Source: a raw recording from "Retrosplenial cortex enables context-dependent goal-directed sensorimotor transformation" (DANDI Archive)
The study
Thirsty head-fixed mice learn to lick for water within 1 s of a 3 ms single-whisker deflection, but only in one of two background noises, which alternate every 20 trials; licking after a tone is always rewarded. The authors ask how context changes cortical activity flow from sensation to movement.

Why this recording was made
One of many sessions imaging left dorsal cortex through the cleared skull; not chosen for its content. Awake male, P83. Marker jRGECO1a (line inferred): brighter means more population calcium; cells are not resolved. One dF/F panel, black -3.4% to white +10.9%, relative to each pixel's 25th percentile in the clip. Anterior right, lateral up, midline at bottom; 27.8 µm pixels; 200 frames of 0.15 s (15 raw frames averaged), so faster events blur. No haemodynamic, motion or bleaching correction; blood volume alters brightness; the top right corner is outside the brain. Events: 2.9 s whisker, pink noise (unrewarded), no lick; 11.7 s whisker, lick ~12.1 s, no water; 19.6 s no-stimulus trial, brown noise (rewarded), no lick; 28.2 s no-stimulus trial, lick ~29.0 s, no water. Other movements are unlisted. Approximate positions (x,y %): whisker S1 (36,42), S2 (34,26); auditory (26,18); tongue/jaw S1 (61,41), M1 (74,52); anterolateral motor (80,66); whisker motor (70,81); retrosplenial (43,90).

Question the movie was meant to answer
Does cortical brightness change around whisker, no-stimulus and lick times, where and when, and does it differ between trials?

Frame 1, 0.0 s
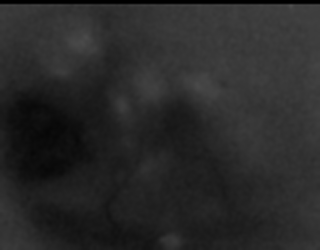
The dorsal cortex of an awake, thirsty mouse is a sheet of connected areas, and jRGECO1a reports pooled calcium from many neurons and their processes in each. A whisker deflection normally travels through brainstem and thalamus to whisker S1 of the opposite hemisphere, then within tens of milliseconds to S2 and whisker motor cortex. Anterolateral motor and tongue/jaw areas help plan and drive licking. The same touch predicts water in one background noise but not the other, so the experiment asks where context lets sensory activity become movement. Here it will compare a whisker trial without a lick, one with a lick, and no-stimulus trials with and without one.

About 3 s before the first whisker stimulus, the cortex is quiet but not uniform. Most areas sit near or somewhat below their low reference level, and no strong sensory or motor focus stands out. Posterior cortex medial to auditory cortex, probably visual, is lowest. Auditory cortex is slightly higher, as are small patches beside whisker S1 and more laterally in somatosensory cortex. The auditory patch could reflect the continuous noise, but spontaneous activity, small movements or uncorrected blood volume could produce the same pattern, and one frame cannot separate them.

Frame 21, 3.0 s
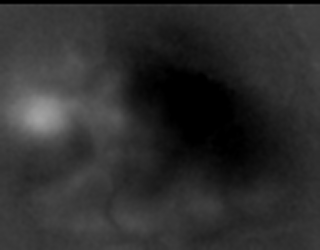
Frontal and orofacial cortex enters a low-calcium state before the unrewarded whisker stimulus, so the touch arrives in a cortex already changing. Tongue/jaw S1 and neighbouring face cortex brighten briefly at 1.1-1.2 s, perhaps with a small face movement. Tongue/jaw S1 falls from 2.1 s and tongue/jaw M1 and anterolateral motor cortex by 2.5 s; by 2.9 s the trough also takes in limb cortex and whisker S1. Face cortex between whisker and tongue/jaw S1 interrupts it with a compact burst at 2.4 s, up about 4% in one step and lost by 2.9 s. Touch can suppress orofacial cortex in a related task [PMC8285666], but this low starts first, so it more likely reflects stillness or a spontaneous fluctuation, with blood volume contributing.

Posterior cortex, probably lateral visual, rose from its initial low and was already a compact focus by 2.5 s, so the touch did not start it, although it is brighter now.

About 0.1 s after the stimulus, whisker S1 climbs about 3% in one 0.15 s step, its steepest rise so far, in a strip reaching S2, with smaller rises along retrosplenial and whisker motor cortex. It still looks modest because it starts inside the trough. Touch first excites whisker S1 and S2 in a related task [PMC8285666], so this fits an early evoked response, but recovery from the trough could contribute and one trial cannot separate them.

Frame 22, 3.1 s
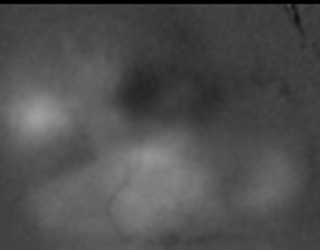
Medial cortex and frontal motor cortex become active together within one 0.15 s step, about 0.2-0.4 s after the unrewarded touch. The strongest new rise, over 5%, lies medial and anterior to whisker S1, probably in trunk and limb somatosensory or parietal cortex, and spreads to retrosplenial cortex. A separate, weaker focus appears at or just beyond anterolateral motor cortex. Tongue/jaw S1 climbs steeply out of its trough but stays relatively low.

Whisker S1 adds only about 0.5% after its steep climb one step earlier, while S2 keeps rising. That order, whisker areas first and medial and frontal areas next, fits a brief touch response followed by something broader, rather than a simple spread of activity across neighbouring cortex. A body movement or brief arousal, perhaps triggered by the touch, would explain the medial activity; sharp streaks at the frontal-lateral edge suggest that the preparation shifted, so part of the change could be motion. The frontal rise without a recorded lick suggests modest activation there need not release licking. The probable visual focus hardly changes, consistent with independent activity.

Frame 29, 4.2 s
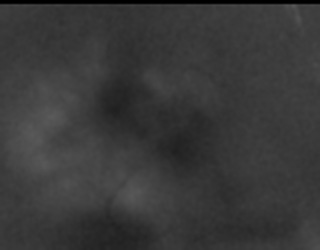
The cortex reaches a peak within about half a second of the unrewarded touch, then becomes quiet together. Medial somatosensory and probably parietal cortex lead, and their peak moves posteriorly and medially toward retrosplenial cortex by 3.5-3.6 s. A second focus appears between S2 and auditory cortex at 3.3 s, while whisker S1 forms no peak of its own. This late, scattered pattern fits a body movement or arousal better than the touch volley alone, though S2 could carry some touch response.

Anterolateral motor cortex is highest at 3.3 s and fades before the medial areas, without a recorded lick, so its activity is brief here. The probable visual focus broadens and fades with the rest, weakening my suggestion that it is independent.

Medial activity falls steeply between 3.6 and 3.9 s. By 4.2 s whisker S1, posterior retrosplenial cortex and cortex medial to tongue/jaw S1 are low, probably from reduced firing plus delayed, light-absorbing blood inflow. The edge streaks reverse contrast, so movement may contribute.

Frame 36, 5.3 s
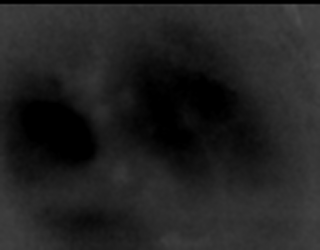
Posterior sensory cortex, probably visual, drops into a deep low-calcium state in repeated steps. It falls by 4.5 s, partly recovers by 4.8 s, dips again at 5.0 s, rebounds at 5.1 s, and is now below the display floor. Blood volume changes too slowly to explain those 0.15 s reversals, so their main cause is probably neuronal: synchronous pauses in firing between bursts of activity. A 3-6 Hz rhythm that locks firing is common in visual cortex of awake, immobile mice and stops when they move [PMC6367010]; such a rhythm is possible here, but the averaging is too coarse to measure its rate.

Somatosensory cortex follows in part. Small lows shift around until 5.1 s, including whisker S1 at 4.3-4.8 s, then tongue/jaw S1 and the probable limb area medial to it darken together, with nearly as much loss in tongue/jaw M1. Whisker S1, partly recovered by 5.0 s, is less affected now. The frontal-edge streaks barely change, so movement of the preparation is an unlikely cause. Starting over 1 s after touch, this looks like a change toward quiet, synchronised cortex rather than a sensory response.

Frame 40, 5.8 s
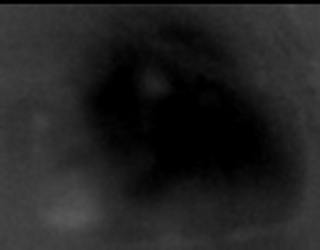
Low-calcium states now move from area to area rather than silencing the whole cortex together. The probable visual cortex stays below the display floor until 5.6 s, partly recovers by 5.7 s and is near reference by 5.8 s, when a new focus rises medial to it, in medial visual or posterior retrosplenial cortex. As it recovers, tongue/jaw S1 and M1 and the probable limb area sink into one deep trough that nearly reaches the floor in anterolateral motor cortex too. Whisker S1, less affected earlier, drops close to the floor at 5.4 s, recovers slightly and falls again now.

Small active patches interrupt these lows. Tongue/jaw S1 brightens within one 0.15 s step at 5.4 s, then fades; auditory cortex is raised at 5.4-5.6 s; and a patch between whisker and tongue/jaw S1 persists inside the trough. Such fast, opposed changes fit local bursts and pauses in firing better than slow blood flow, though blood volume could deepen the troughs. A small face movement could have caused the tongue/jaw burst. Nearly 3 s after touch, this probably reflects internal state.

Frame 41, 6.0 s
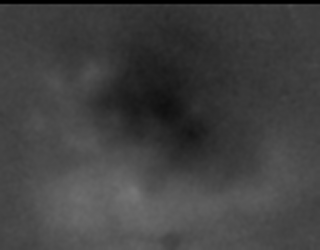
The low-calcium state lifts across nearly the whole dorsal cortex within one 0.15 s step, and activity returns most strongly along the medial side. The focus in medial visual or posterior retrosplenial cortex widens toward probable parietal cortex, where a small new peak forms. A raised band continues forward through retrosplenial cortex to whisker motor cortex. Retrosplenial, parietal and medial motor areas are reciprocally connected and often fluctuate together in mice, so this is probably a shared internal burst; a small movement or arousal could also drive it.

Tongue/jaw M1 rebounds strongly and tongue/jaw S1 partly, leaving the trough between whisker and tongue/jaw S1 and in the probable limb area. The patch that had persisted in that trough no longer stands out, while a small one appears near S2. Whisker S1 stays low, 3 s after touch, which argues against a delayed touch response. The speed favours neurons resuming firing over blood flow, although a contrast reversal at the midline leaves room for slight movement.

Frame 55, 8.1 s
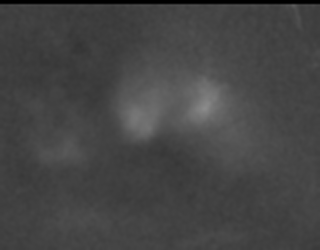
Face-related somatosensory cortex moves from deep quiet to focal activity 5 s after the last touch, most likely because the mouse moves its face. The trough in somatosensory cortex shallows by 6.3 s and has mostly lifted by 6.8 s, while the medial burst fades. Tongue/jaw S1 and a patch between it and whisker S1 then brighten together at 7.8 s and strengthen by 8.1 s, when the second patch peaks just anteromedial to whisker S1.

Two separate foci with darker cortex medial to them fit input to specific body-map regions better than general arousal or slow blood flow. Whisking with a jaw or tongue movement could return sensory signals to both, though a spontaneous burst remains possible. Tongue/jaw M1 rises only faintly and anterolateral motor cortex forms no peak, so this shows no clear lick-like motor activation.

Probable visual cortex drops briefly at 7.0 s and rebounds by 7.4 s, supporting continued local pauses and bursts. Auditory cortex dips at 6.3 and 7.8 s despite continuous noise, weakening noise as the cause of its earlier brightness.

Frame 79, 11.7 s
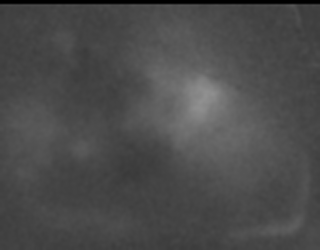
Orofacial cortex is already strongly active when the second touch arrives, about 0.4 s before the recorded lick. Tongue/jaw S1 forms a focus by 11.1 s, while frontal medial cortex is low. By 11.7 s it is much brighter, and activity spans lateral somatosensory cortex and tongue/jaw M1. Whisker S1 has no peak, so this is probably not the touch response. Jaw or tongue movement could drive it, as could lick preparation that began spontaneously. The curved brightening at the frontal-medial edge suggests that the preparation shifted or that vessels changed, consistent with movement.

Before this, the paired face foci collapse by 8.7 s, ending that brief burst, and weaker somatosensory patches come and go. Auditory cortex is active at 9.3-9.9 s but low by 11.1 s, and probable visual cortex peaks at 10.5 s; these local fluctuations, with no listed event, most likely reflect internal state. Any whisker response must now be read against ongoing orofacial activity.

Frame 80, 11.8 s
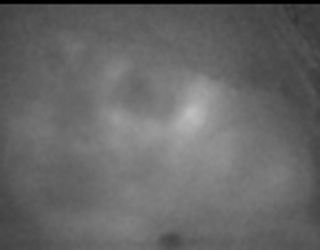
Nearly the whole dorsal cortex becomes active within one 0.15 s step, about 0.1-0.3 s after the second touch and just before the recorded lick. A strip from S2 through whisker S1 rises about 3%, with small foci at the medial side of whisker S1 and at or beside S2, both absent in the step that contains the touch. Whisker S1 and S2 also rose together, at a similar delay, after the first touch without a lick, so this pairing is the best evidence for a touch response in either trial. It is not isolated: the quiet limb, parietal and retrosplenial areas rise as much, while cortex between the whisker and tongue/jaw foci stays relatively low.

Tongue/jaw S1 remains the brightest area, but it was already active and now rises less, with its peak moving medially; anterolateral motor cortex gains about as much and tongue/jaw M1 somewhat less. Touch, developing lick preparation, face movement and arousal probably overlap here. Medial cortex also rose after the first touch without a lick, so that broad rise alone does not predict licking. The frontal-edge band vanishes and a midline spot darkens, so movement or vessel changes may contribute, but they hardly explain the separate foci.

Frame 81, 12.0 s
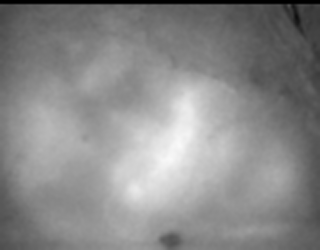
Limb and trunk somatosensory cortex now joins the orofacial activity, making one continuous arc in the step that spans the recorded lick. The arc runs from tongue/jaw S1 medially and posteriorly through the probable forelimb and hindlimb areas, ending in a small separate peak. Those medial areas, which began rising one step ago, now rise most, by about 5%. The mouse is probably moving its body along with its jaw and tongue; tongue movement begins before spout contact, so sensory return and motor drive may already overlap.

Tongue/jaw M1 brightens, and anterolateral motor cortex forms a distinct focus, fitting lick drive, though one also appeared after the first touch without a lick. Probable visual cortex rises too, suggesting arousal.

The small focus beside whisker S1 no longer stands out, and the S2 patch extends toward auditory cortex, so any touch response is brief or masked. Sharper frontal-lateral edge streaks support movement, but blood flow is too slow to explain this jump.

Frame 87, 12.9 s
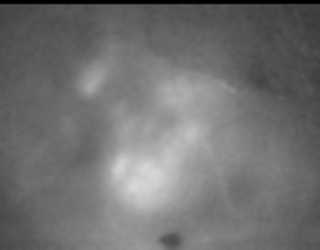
Sensorimotor cortex reaches its strongest activity so far around the recorded lick, then quiets in stages. By 12.2 s tongue/jaw S1 and the probable forelimb, hindlimb and trunk areas exceed the display range, so their true peak and order are hidden. Licking and body movement together explain this best. Tongue/jaw M1 and anterolateral motor cortex also rise, but less, to about 7%.

Probable visual cortex fades fastest, to about a third of its peak by 12.8 s. Tongue/jaw S1, forelimb cortex, tongue/jaw M1 and anterolateral motor cortex decline together, still near three-quarters of their visible peaks at 12.6 s. Probable hindlimb/trunk cortex stays strong until 12.8 s; indicator decay slows every area's fall, but this lag suggests continued body movement or posture adjustment. The same region led after the first touch without a lick, so the clearer difference here is the orofacial activity.

Vessel-like lines and frontal-lateral texture appear from 12.2 s and fade by 12.9 s, consistent with preparation movement ending. A compact patch just posteromedial to S2 persists, over 1 s after touch, so probably reflects ongoing sensory input rather than the first volley.

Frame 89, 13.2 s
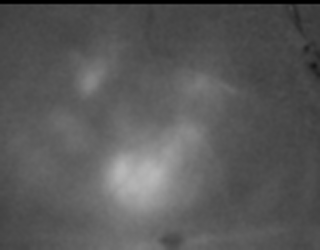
Probable hindlimb and trunk cortex fires a brief second burst about 1 s after the lick, while the orofacial network shuts down. By 13.1 s it and the band reaching forward into probable forelimb cortex brighten again, as tongue/jaw S1, tongue/jaw M1 and anterolateral motor cortex fade. This re-rise cannot be lingering indicator signal, so it strengthens the case for continued body movement or posture adjustment, now largely separate from licking.

By 13.2 s almost the whole cortex has dimmed, but the limb/trunk region remains clearly highest. The patch posteromedial to S2 fades too, and only a weak spot remains lateral to tongue/jaw S1. Falling firing probably leads, with delayed blood inflow perhaps absorbing some light. The drop is fast and widespread, and dark lines reappear at the frontal-lateral edge, so movement of the preparation may add to it; my suggestion that this movement had ended by 12.9 s was premature.

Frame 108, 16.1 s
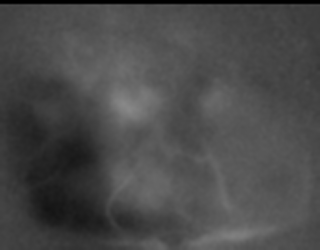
The mouse probably keeps its limbs or trunk active for about two more seconds, then stops. Limb/trunk cortex stays strong through 15.4 s, with a surge at 14.4 s when probable forelimb cortex doubles in one step, while tongue/jaw S1 fades by 14.1 s, so my "brief second burst" was the start of sustained activity, well separated from the lick. The patch posteromedial to S2 also persists and fades as the limb activity collapses between 15.4 and 15.8 s. It barely follows the surge, so their shared ending only weakly suggests a linked body representation in or near S2. Vessel contrast reverses and the frontal-lateral texture vanishes at this transition, consistent with the preparation returning as posture changes; slower blood-volume change may contribute.

As this ends, a compact focus appears in whisker S1 at 15.4 s, rising about 4% in one step, more than after either touch, with smaller rises in S2 and whisker motor cortex. It is broader by 16.1 s. No whisker stimulus is listed, so self-generated whisking or a spontaneous burst is likely.

Probable visual and posterior retrosplenial cortex then plunge between 15.9 and 16.1 s. This resembles the low-calcium state after the first touch, probably synchronised pauses in firing as the mouse becomes quiet.

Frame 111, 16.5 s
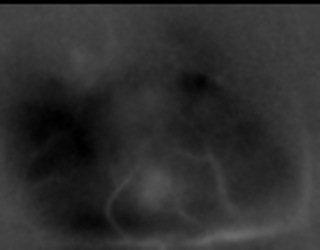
Somatosensory cortex now joins posterior cortex in alternating bursts and pauses, most likely because the mouse has become quiet after moving. The whisker S1 focus shrinks by 16.2 s, returns at 16.4 s with its peak shifted anteriorly, toward tongue/jaw S1, and is almost gone by 16.5 s. Probable visual cortex also recovers partly at 16.4 s, then sinks further. Such fast reversals fit synchronised firing and silence better than slow blood flow, and the steady vessel lines argue against preparation movement. Whisker motor cortex forms no distinct matching focus, so a spontaneous whisker S1 burst now seems more likely than whisking, though small movements remain possible.

Tongue/jaw S1 loses its weak focus by 16.2 s as a compact trough opens at its lateral side, persisting to 16.5 s, when tongue/jaw M1 is also low. These areas do not follow the whisker S1 rebound, so the pauses are partly local. A small patch in probable hindlimb/trunk cortex is spared, perhaps reflecting residual postural input.

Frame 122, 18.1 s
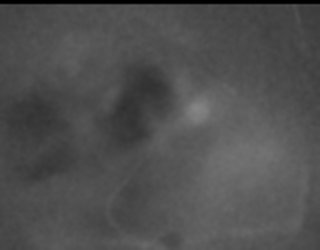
The low-calcium state moves forward out of posterior cortex into face somatosensory and orofacial motor cortex, then gives way to activity there, all without a listed event. Probable visual cortex largely recovers by 16.8 s as a broad trough opens from near whisker S1 through tongue/jaw S1 and M1. Whisker S1 then produces a compact burst at 17.0-17.1 s beside that trough, again rising more steeply than after either touch, but has lost it by 17.4 s, when the deepest low has shifted posteriorly, just anterior to whisker S1. This repeated burst without a stimulus supports spontaneous local firing, though unlisted whisker movement remains possible, and shows how readily whisker S1 activates between touches.

The trough shallows by 17.9 s and mostly lifts by 18.1 s, persisting just anterior to whisker S1. Tongue/jaw S1 forms a compact focus, tongue/jaw M1 and nearby frontal cortex rise broadly, and visual cortex dips again. A jaw or tongue movement could drive this pairing, and the fading midline streak permits slight movement, but a spontaneous rebound is equally possible.

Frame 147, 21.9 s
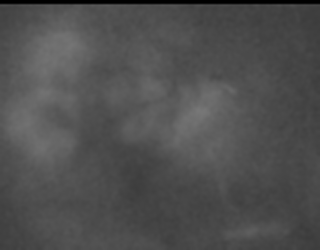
Orofacial cortex is active around the no-stimulus time and again for over a second soon after it, without a recorded lick. The trough anterior to whisker S1 gives way to foci there by 18.8 s, and by 19.4 s tongue/jaw S1 and M1 are both raised, 0.2 s before that time. They weaken by 19.8 s, the peak lies in probable limb cortex at 20.1 s, and face cortex then strengthens with tongue/jaw S1, which stays near 2-4% until 21.9 s. Face movement with a limb adjustment could explain this, but none is listed. It is weaker than at the 12.1 s lick, yet it shows that joint tongue/jaw S1 and M1 activity need not mean licking. Whisker S1 has no step comparable to those after touch.

Auditory cortex fires at 18.3-18.6 s and more strongly at 21.2-21.4 s, largely fading by 21.9 s. The noise became brown at some unlisted moment after the first touch, so the first burst could mark that change. The second suggests an unlisted or self-made sound, with a weak medial rise at its onset perhaps reflecting arousal; either could be spontaneous. Probable visual cortex rises at 18.8, 20.7 and 21.9 s with lows between, consistent with continuing internal fluctuations.

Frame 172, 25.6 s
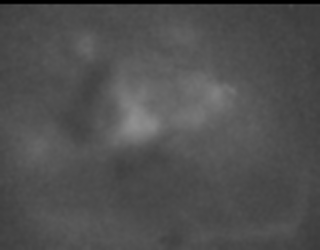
Face somatosensory cortex becomes active repeatedly, with no listed event, possibly because the mouse whisks and moves its face. At 22.5 s compact foci appear in whisker S1 and just anteromedial to it while tongue/jaw S1 is active. The whisker foci are gone by 23.1 s, as tongue/jaw S1 and M1 remain raised and medial cortex sinks into a shallow trough. Cortex between whisker and tongue/jaw S1 then bursts alone for one 0.15 s step at 23.4 s, reaching nearly 5%. Orofacial activity fades, and tongue/jaw S1 dips slightly below reference by 24.0 s.

By 25.1 s a strong focus returns anteromedial to whisker S1, with an arm reaching into it, and tongue/jaw S1 joins by 25.5 s. This pairing resembles 8.1 s, supporting a recurring face movement, though the focus may include limb or trunk cortex. Whisker motor and retrosplenial cortex rise broadly at 25.1 s but not as a distinct focus, so a spontaneous burst remains possible. Cortex posterior to whisker S1 is low at 25.6 s, so this is not general arousal. The weakening midline streak permits slight movement. The no-stimulus time is still 2.6 s away.

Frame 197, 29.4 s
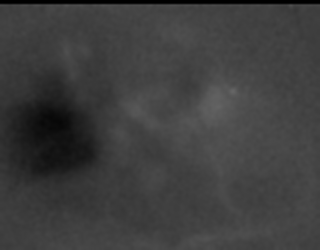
Licking now occurs without the broad sensorimotor activation seen around the 12.1 s lick. Tongue/jaw S1 and M1 are active together at 26.9 s, fade by 27.6 s, rise again at 27.9 s and leave small foci at the no-stimulus time, 28.2 s, beside a trough reaching toward whisker S1. By 28.8 s, 0.2 s before the lick, these foci are nearly gone; a compact focus stands out just medial to whisker S1, in whisker or trunk cortex, with a weaker one in face cortex. In the step spanning the lick tongue/jaw S1 is no brighter than average, then reaches only about 2% just afterward, at 29.2-29.4 s, probably by sensory return from the lick. The sustained limb/trunk activity that followed the first lick is absent, so licking alone did not require it; separate body movement remains its likely cause.

Probable visual cortex, raised at 27.6 s, drops about 3% in one 0.15 s step at 28.5 s and approaches the display floor by 29.4 s. Paused firing probably leads, perhaps deepened by blood volume. Because this low spans a lick, I was too ready to read such lows as signs of a mouse becoming still.

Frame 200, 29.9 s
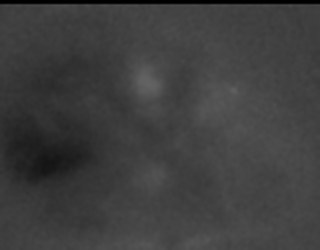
Face somatosensory cortex forms a compact focus 0.6-0.9 s after the lick, while probable visual cortex begins to recover. A weak ridge just anterior to whisker S1 sharpens by 29.6 s, then its peak moves anterolaterally, toward probable rostral-whisker or lip cortex, by 29.9 s, about 0.35 mm in 0.3 s. Whisker or lip movement after the unrewarded lick could drive successive parts of the face map; a spontaneous travelling burst is equally possible. Tongue/jaw S1 stays only modestly raised and the small limb/trunk patch stays weak, so the broad activation of the first lick has still not appeared.

Probable visual cortex recovers from its lateral side, leaving a medial trough. A separate low in medial visual or posterior retrosplenial cortex appears at 29.7 s and largely lifts one step later, favouring a brief firing pause over slow blood flow.

Across these single trials, whisker S1 and S2 rise together soon after both touches and at neither no-stimulus time, but whisker S1 bursts as steeply at 15.4 and 17.0 s without a listed touch. Lick trials share no single pattern, so ongoing face, body and internal activity still outweighs most trial differences.

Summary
Touch normally reaches whisker S1 through brainstem and thalamus, then S2 and motor cortex; context and thirst help decide whether licking follows. Here these signals ride on large internal and movement-related activity. The first touch, without a lick, arrived during an orofacial low. Whisker S1 and S2 rose at 3.0 s, then medial somatosensory, parietal, retrosplenial and frontal cortex at 3.1-3.6 s. Probable visual cortex fell below the display floor around 5.3 s, and the low shifted into orofacial and limb cortex by 5.8 s before lifting at 6.0 s. Tongue/jaw S1 was already active before the second touch at 11.7 s. Whisker S1 and S2 rose again at 11.8 s, and by 12.0 s an arc joined tongue/jaw S1 to limb and trunk cortex, exceeding the display range by 12.2 s around the lick. Limb/trunk activity lasted until about 15.4 s, probably through body movement. Posterior cortex sank again by 16.5 s. Later, tongue/jaw areas were active at 19.4 s and 20.2-21.9 s without a lick, and the 29.0 s lick brought only modest activity.

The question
Partly. Whisker S1 and S2 rise together within 0.1-0.3 s of both touches (3.0 s; 11.8 s), whisker S1 by about 3% in one step, and at neither no-stimulus time. This is the best candidate touch response, but whisker S1 rises as steeply at 15.4 and 17.0 s without a listed stimulus, and another clip from this mouse shows no such rise after one touch. Medial and frontal cortex follow within about 0.5 s (3.1-3.6 s; 11.8-12.2 s), far more strongly and with more orofacial activity in the lick trial, where tongue/jaw S1 was rising before touch. No-stimulus trials lack a comparable rise, even with the lick (28.8-29.9 s). Context, stimulus and licking vary together across four single trials, and movement, blood volume and 0.15 s averaging prevent a causal comparison.

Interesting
1. Probable visual cortex drops and rebounds within 0.15-0.3 s (4.5-5.3 s, 16.1-16.5 s), and twice the low then moves into sensorimotor cortex (5.8 s, 16.8 s). This could mean local synchronised pauses in firing, perhaps like the 3-6 Hz rhythm of awake immobile mice [PMC6367010]. I am moderately sure they are neuronal, less sure of their rhythm. Test with unaveraged frames, haemodynamic correction, visual cortex electrophysiology and pupil tracking.

2. Limb/trunk cortex stays active until about 15.4 s, long after tongue/jaw S1 fades, and a patch posteromedial to S2 ends with it. This could be a linked body representation in or near S2 during posture change. I am fairly sure they end together, but the patch barely follows the limb surge at 14.4 s, so the link is weak. Test with body video, limb stimulation mapping and motion correction.

3. Face somatosensory foci recur without listed stimuli: at 8.1, 22.5 and 25.6 s with tongue/jaw S1, in face cortex at 2.4 and 23.4 s, and in whisker S1 at 15.4 and 17.0 s. Self-generated face movement or spontaneous bursts could explain them; I cannot choose. Test with whisker and jaw video, or by blocking facial sensory input.

